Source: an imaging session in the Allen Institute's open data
# Fast motion drives one thin sheet of visual cortex and quiets the sheet beneath it

In the primary visual cortex of this mouse, two sheets of neurons only 40 µm apart did opposite things, on average, when stripes swept quickly across the screen. At 210 µm below the surface, nearly a third of the cells preferred the fastest patterns shown. At 250 µm, nearly two thirds became less active than they were in front of an empty screen. The two sheets also differed in their spontaneous activity and in how running affected them. Their cell bodies were the same size, so the border showed in what the cells did and hardly in how they looked.

The mouse was unusual too. It ran for 93% of the hour, at a median of 63 cm/s. What follows is therefore a portrait of cortex during hard running, a state in which this circuit proved remarkably sensitive to faint patterns.

## The circuit and the experiment

Primary visual cortex receives signals from the eye by way of the thalamus. They arrive most densely in layer 4 and pass to layers 2/3 and 5. Many neurons respond to edges of one orientation moving in one direction, while local inhibitory cells limit how much of the network is active at once.

This seven-month-old female carried a calcium indicator, jGCaMP8s, confined to the cell bodies of both excitatory and inhibitory neurons. The two classes cannot be told apart here. A two-photon microscope followed 3,945 neurons at eight depths from 44 to 330 µm, in a column 400 µm wide, about nine times a second. Activity is given as ΔF/F, the percentage change in a cell's brightness, which is an indirect measure of firing.

The top plane had the scattered cells typical of layer 1. Cell bodies were smallest at 210 and 250 µm, a little over 80 µm² in cross-section, and reached 124 µm² at 330 µm. That suggests the two sheets lie in or at the edges of layer 4, with layer 5 beginning below. These layer names are inferences, and the stated depths are shallow for them.

The mouse had no task. It saw 1,092 drifting gratings, each lasting two seconds and moving in one of eight directions, with a second of grey between them. Some blocks varied contrast from 5% to 80%, with one stripe cycle passing per second (1 Hz). Others held contrast at 80% and varied the rate from 1 to 15 Hz, or 25 to 375 degrees per second. Twenty-eight blank trials and six minutes of grey screen showed what the cells did without a pattern.

Much was as expected. In the blocks that varied the rate, 69% of neurons were clearly excited by at least one grating, and 63% of those preferred 1 or 2 Hz. Half responded at least three times as much to their best direction as to its opposite.

## A sheet of cells for fast motion

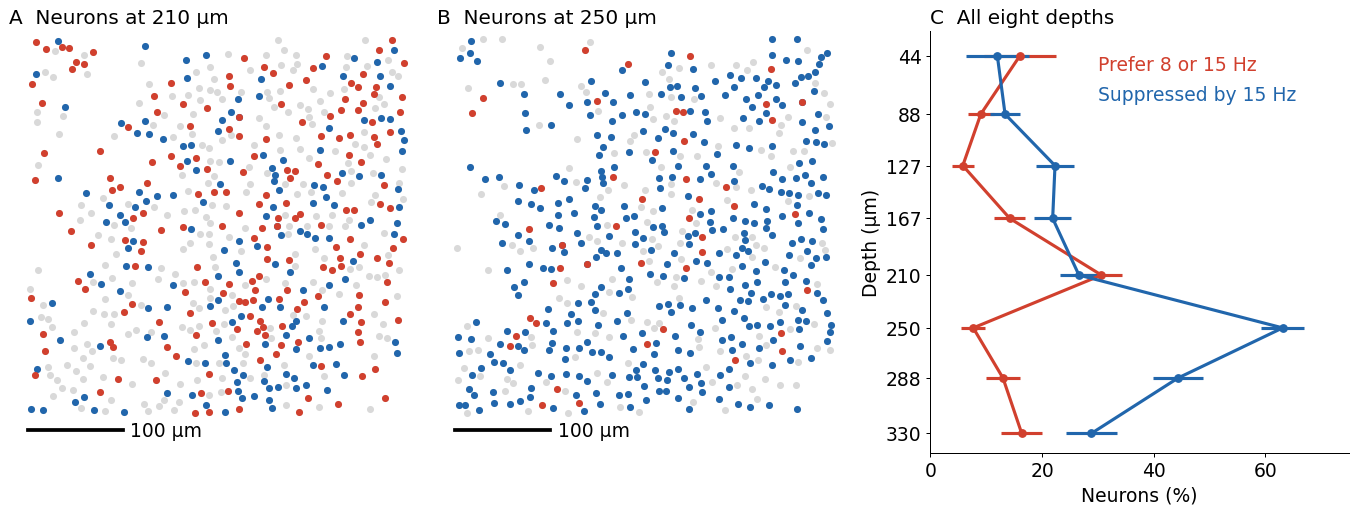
Each dot in A and B is a neuron. Red cells responded best at 8 or 15 Hz, blue cells were suppressed by 15 Hz gratings, and grey cells were neither. Panel C gives the proportions at every depth, with 95% intervals.

Fast-preferring cells made up 31% of the neurons at 210 µm (190 of 620). They were 14% of the plane above, 8% of the plane below and 6% to 16% elsewhere. The enrichment covered all four quarters of the field, so it formed a sheet, less than about 80 µm thick. It was there in both halves of the hour, at 32% and 29%. It also held during running alone and after removal of the glow from surrounding tissue.

At high rates these cells signalled the tilt of the stripes more than their direction. The typical one gave no response to stripes at right angles to its favourite, yet only about three in ten favoured one direction at least threefold over its opposite. This reflected the rate more than the cells. Among fast cells that also responded to slow gratings, 65% were that selective at 1 or 2 Hz, close to the 70% of their slow-preferring neighbours, but only 20% were at 8 or 15 Hz. Direction selectivity is thought to rest on delays between inputs, which may suit only slower motion. Across the column, 49% of cells preferring 15 Hz favoured horizontal stripes moving up or down, twice the share among cells preferring 1 Hz.

The sheet still carried the most information about fast motion. Forty random cells from 210 µm identified the direction of a 15 Hz grating on 96% of held-out trials. Forty from 250 µm managed 88%, from 167 µm 76%, and from 88 or 127 µm about 60%.

One explanation is strong, direct input from the thalamus. In anaesthetised mice, the thalamus follows higher rates than the cortex does (Camillo and colleagues, 2020). Here, the 210 µm plane had the largest rise in the first tenth of a second of a strong grating, with 167 µm close behind. Like their neighbours, most of its fast cells that responded to slow gratings pulsed with each passing stripe, as cells near the input stage usually do. No connections were measured, however, and a distinct cell type with faster synapses would fit equally well.

## The sheet below is busy until fast motion arrives

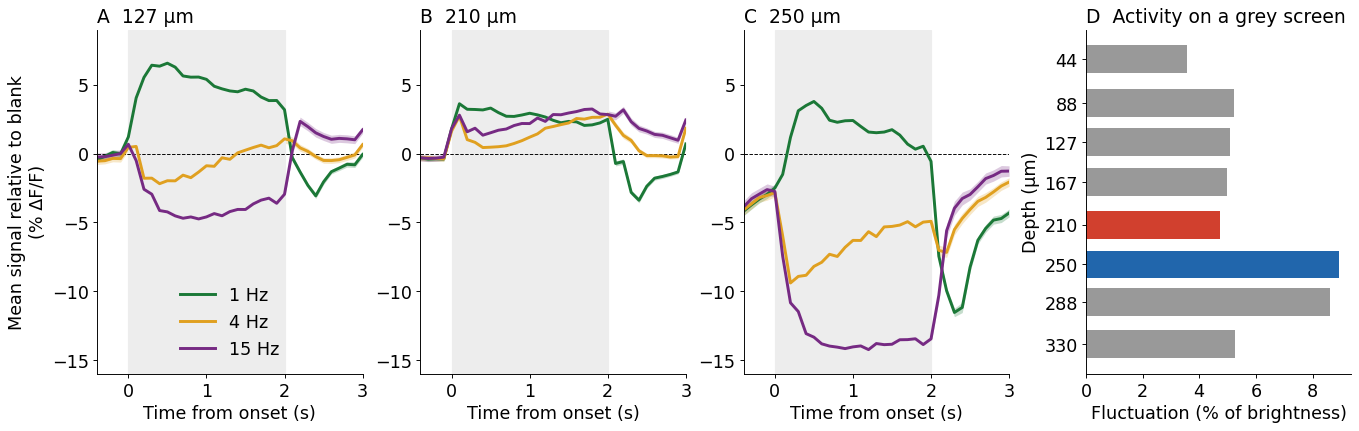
Panels A to C show mean activity at three depths, with the grating period shaded and the blank-screen level at zero. Gratings at 1 Hz raised activity at all three. Gratings at 15 Hz lowered the average at every depth except 210 µm. Even there, only the fast cells held it up: they rose by 19% ΔF/F while the rest fell by about 5%.

The fall was deepest at 250 µm. There, 63% of cells were significantly suppressed, compared with 27% at 210 µm and 44% at 288 µm. The plane's mean signal dropped by 13.7% ΔF/F (8% of raw brightness) while the plane above rose by 2.4%. It lay below the blank level on every one of 106 trials. Suppression deepened steadily from 2 to 15 Hz and, at the top rate, was nearly equal for all directions. It was half complete about a tenth of a second after the cells at 210 µm began to respond.

The mouse slowed slightly during fast gratings, but the drop was the same, 13.6%, on trials when it kept running fast. The cell bodies lost almost three times as much light as the surrounding tissue, and 52% of cells remained suppressed when that background was subtracted in full. A stray-light or blood-flow artefact would also struggle to push adjacent planes in opposite directions.

Part of the explanation is that these cells had more activity to lose. On the grey screen their signals fluctuated 1.9 times as much as those at 210 µm (panel D). Throughout the column, 53% of the most spontaneously active quarter of cells were suppressed, against 9% of the quietest quarter. Among those busiest cells the gap between the sheets halved, with 57% suppressed at 210 µm and 75% at 250 µm. Electrode recordings find long-term firing rates lowest in the upper layers and highest in layer 5 (Senzai and colleagues, 2019). The step seen here may be the start of that active deep zone.

Fast gratings probably recruit widespread inhibition while exciting only a few cells strongly enough to overcome it. They could instead withdraw a steady excitatory drive. It is tempting to think that the fast sheet itself shuts down its neighbour, but trials with stronger responses in the fast cells did not have deeper suppression below (correlation 0.07, indistinguishable from zero).

## Contrast changes which cells respond, and how soon

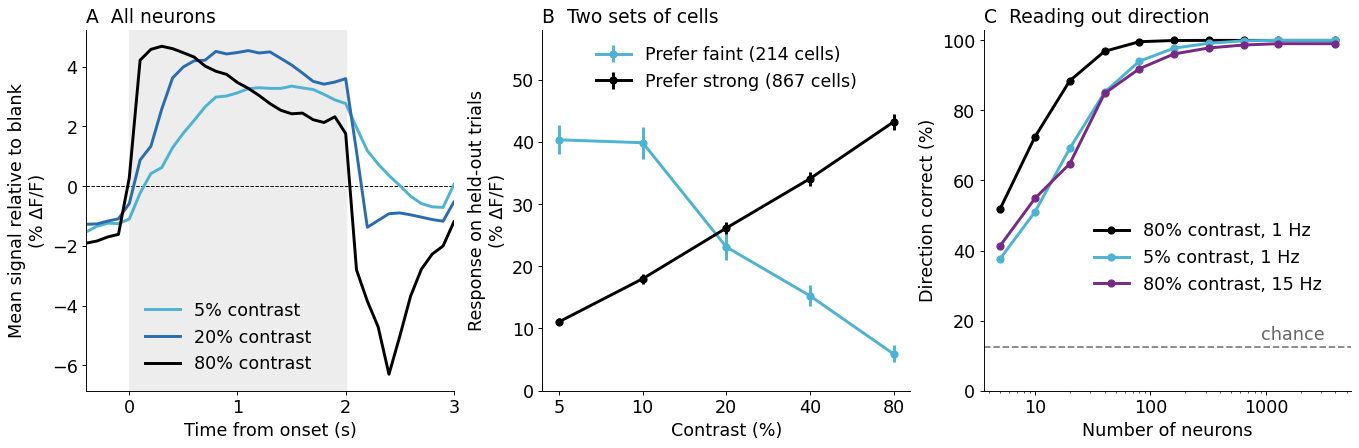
A sixteenfold increase in contrast changed the column's average response only modestly. It was 2.7% ΔF/F at 5% contrast, peaked at 3.9% at 20% contrast, and fell back to 3.2% at 80%. Depths partly cancelled: between 20% and 80% contrast, responses grew by nearly a third at 88 µm but fell by half or more at 210 and 250 µm. Timing changed too (panel A). The response to the faintest grating reached half its height about 0.3 seconds later than the response to the strongest.

Beneath the steady average, cells traded places. Of all neurons, 28% responded significantly more to strong gratings than to faint ones, and 9% did the reverse. The faint-preferring cells were not marginal responders. Those identified in the first half of the session gave 40% ΔF/F to a 5% grating in the second half, and only 6% to an 80% grating (panel B). Almost all of them, 96%, kept their preference. Their best responses were about as large as those of the cells that preferred strong gratings.

Millman and colleagues (2020) described faint-preferring excitatory cells in this area. They proposed that VIP interneurons, which inhibit other inhibitory cells, amplify weak input, while somatostatin interneurons take over at high contrast. That arrangement would explain both the flat average and the exchange of cells, especially in a running animal.

They found such cells commonest in layer 2/3, substantial in layer 4 and rare below. Here they made up 6% to 12% of cells at every depth, in a column that probably only just reaches layer 5. In that study, layer 2/3 cells favoured front-to-back motion only at low contrast. Here the planes from 88 to 167 µm responded about twice as much to that motion as to its reverse, at low and high contrast alike.

## Eighty neurons reveal the direction of a faint grating

At 5% contrast, 68% of neurons already distinguished among the directions, compared with 90% at full strength and under 1% for shuffled trials. Eighty random neurons identified which of the eight directions was on screen on 94% of held-out trials (panel C). Forty reached 85%, and the whole population made no errors. At 80% contrast, twenty neurons gave 89% and forty gave 97%. Cutting contrast sixteenfold thus cost only a little more than a doubling of the cells needed. The mouse's running speed revealed nothing about the direction of the faint gratings.

The direction patterns evoked by the faintest and strongest gratings were only partly alike, with a correlation of 0.50 after allowing for noise. A readout trained on the strongest gratings classified virtually every faint one correctly when it used all the cells, but only about 60% when it used eighty. Changing the rate was more disruptive. The pattern at 15 Hz correlated about 0.3 with that at 1 Hz, and the full readout fell to 63%. Nine in ten of its errors named the exactly opposite direction, so the tilt of the stripes survived.

A downstream area pooling several hundred cells could therefore use one set of connections for direction across these contrasts, probably because enough cells keep their preferred direction as their response grows or shrinks. It would need to listen to partly different cells for the direction of fast motion. Whether the mouse perceived the faint gratings was not tested.

## Running doubles responses and reveals the same border

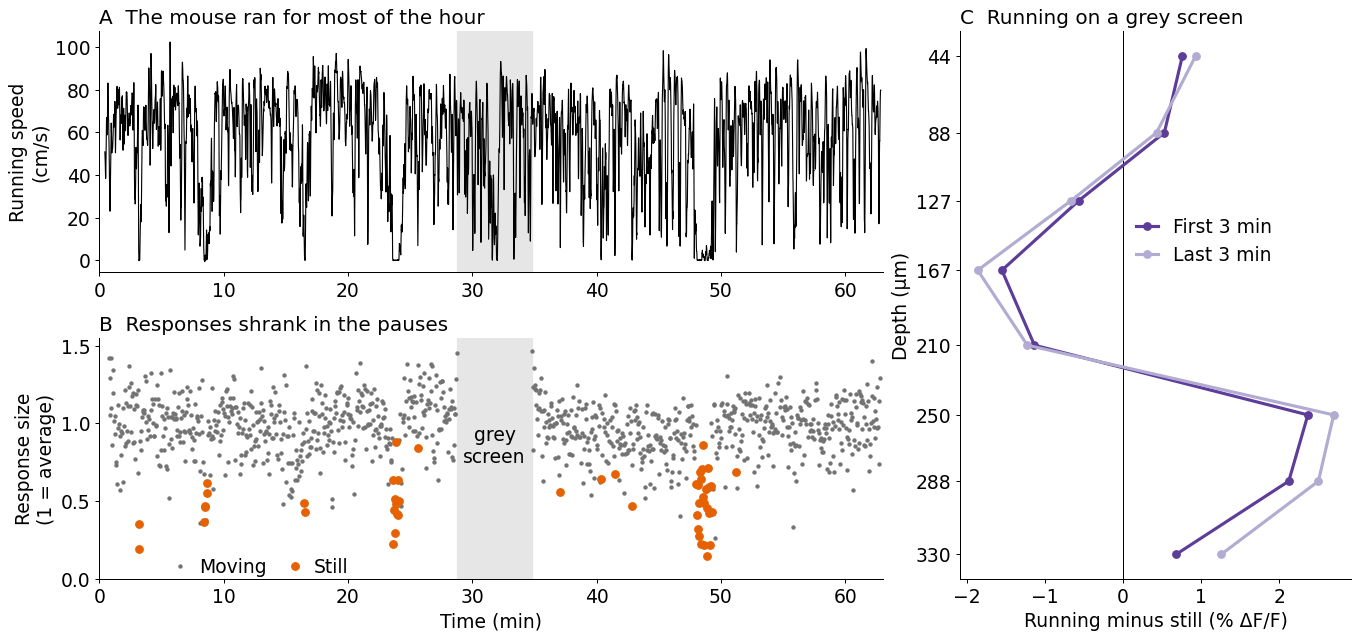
The mouse was still (under 5 cm/s) for only 49 gratings, most of them in two long pauses. On those trials, the cells that normally responded to the grating gave half their usual response (panels A and B). The effect was graded. Relative to the session average, responses were 0.50 at rest, 0.80 at 5 to 30 cm/s, 0.92 at 30 to 50 cm/s and 1.04 above 70 cm/s. The message survived the loss of volume: a readout trained during running got 48 of the 49 still trials right.

The deeper sheet depended most on running. At rest, cells at 250 µm kept only 30% of their running response. Cells at 210 µm kept 60%, and the fast-preferring cells among them kept 70%.

During the long grey screen, the effect of running changed sign at the same border (panel C). Running lowered activity at 167 and 210 µm, by 1.7% and 1.2% ΔF/F. It raised activity at 250 and 288 µm, by 2.5% and 2.3%, and slightly near the surface. The profile repeated in both halves of the period, but rests on just 39 seconds of stillness, mostly stops shorter than two seconds. In the grey gaps between gratings, the fall at 167 and 210 µm appeared again, while the deep rise did not.

Because these effects cancel, the column's average activity hardly tracked speed (correlation −0.09). Individual cells did. Forty of them predicted 34% of the variance in speed on held-out stretches of grey screen, and all of them together predicted 76%.

Running is known to raise visual responses, with effects that depend on cell type and on what is on the screen (Pakan and colleagues, 2016). A plausible guess is that it supplies excitation to the deeper sheet while tightening inhibition just above. Running cannot be separated from arousal here, and small shifts of the brain may contribute to the grey-screen differences and the speed prediction.

## Adaptation lasts seconds and does not build over the hour

Strong, slow gratings left a brief hole in activity when they ended. From 0.3 to 0.6 seconds after an 80% grating, the column averaged 4.9% ΔF/F below the blank level, a dip larger than the response itself. About a third of all cells were significantly depressed, and the 250 µm sheet again fell furthest. The dip shrank at lower contrast and was absent at 5%. Gratings at 15 Hz left the opposite trace, a rebound above the blank level in the upper planes. Inhibition or cellular fatigue that outlasts the input would produce the dip, and release from suppression would produce the rebound.

The well-driven cells did not fade while a grating was on, although the population mean sagged during strong, slow ones. Responses to 4 Hz actually grew. In 605 cells driven well by both rates, the late part of the response exceeded the early part by 37% at 4 Hz and by 11% at 1 Hz. The cells and response sizes were matched, so a sluggish indicator is unlikely to be the whole cause. An initial wave of inhibition that weakens over a second is one possibility.

A break from gratings left the circuit briefly more responsive. The first five gratings of the session evoked responses 24% larger than later ones in that block, and the first five after the long grey period were 29% larger. Recovery from adaptation and a burst of alertness are both candidates. Repeating a direction on consecutive trials had no clear effect.

Over the hour, little changed. Responses during running were 1.02 of the average in the first half and 0.99 in the second. A direction readout trained on the first half was 99.8% correct on the second.

## Spontaneous activity carries a faint trace of tuning

With nothing on the screen, cells that liked the same gratings still tended to be active together. Pairs with very similar tuning had a mean correlation of 0.05, against 0.01 for pairs with unrelated tuning. Touching or overlapping cells did not account for this, and a difference remained after allowing for running and for column-wide fluctuations.

The resemblance was small in absolute terms. The seven main population patterns that distinguish grating directions held 25% of the variance in responses to gratings, but only 0.9% on the grey screen. That is still three to five times the share held by the same patterns scrambled among cells, depending on how cells are weighted. Preferential connections between similarly tuned neurons, or shared inputs, probably leave this trace.

## What one column can tell us

Four measurements change abruptly between 210 and 250 µm: preference for fast motion, suppression by it, spontaneous activity and the effect of running. They are not all independent, since spontaneous activity makes suppression visible. Together they suggest a quiet sheet that reports the stimulus fairly faithfully, lying on a busy one that depends more on the animal's state. Responsiveness and selectivity are known to vary with depth in this area (O'Herron and colleagues, 2020), but an average across a conventional layer could hide a step this sharp.

The evidence is one column in one mouse, with one imaging plane through each sheet and no measure of eye movements. Only one stripe width was shown, so a preference for speed cannot be separated from a preference for rapid flicker. Whether the border marks a change of cell type or the edge of a band of thalamic input will take molecular identification of these cells, and more animals, to decide.

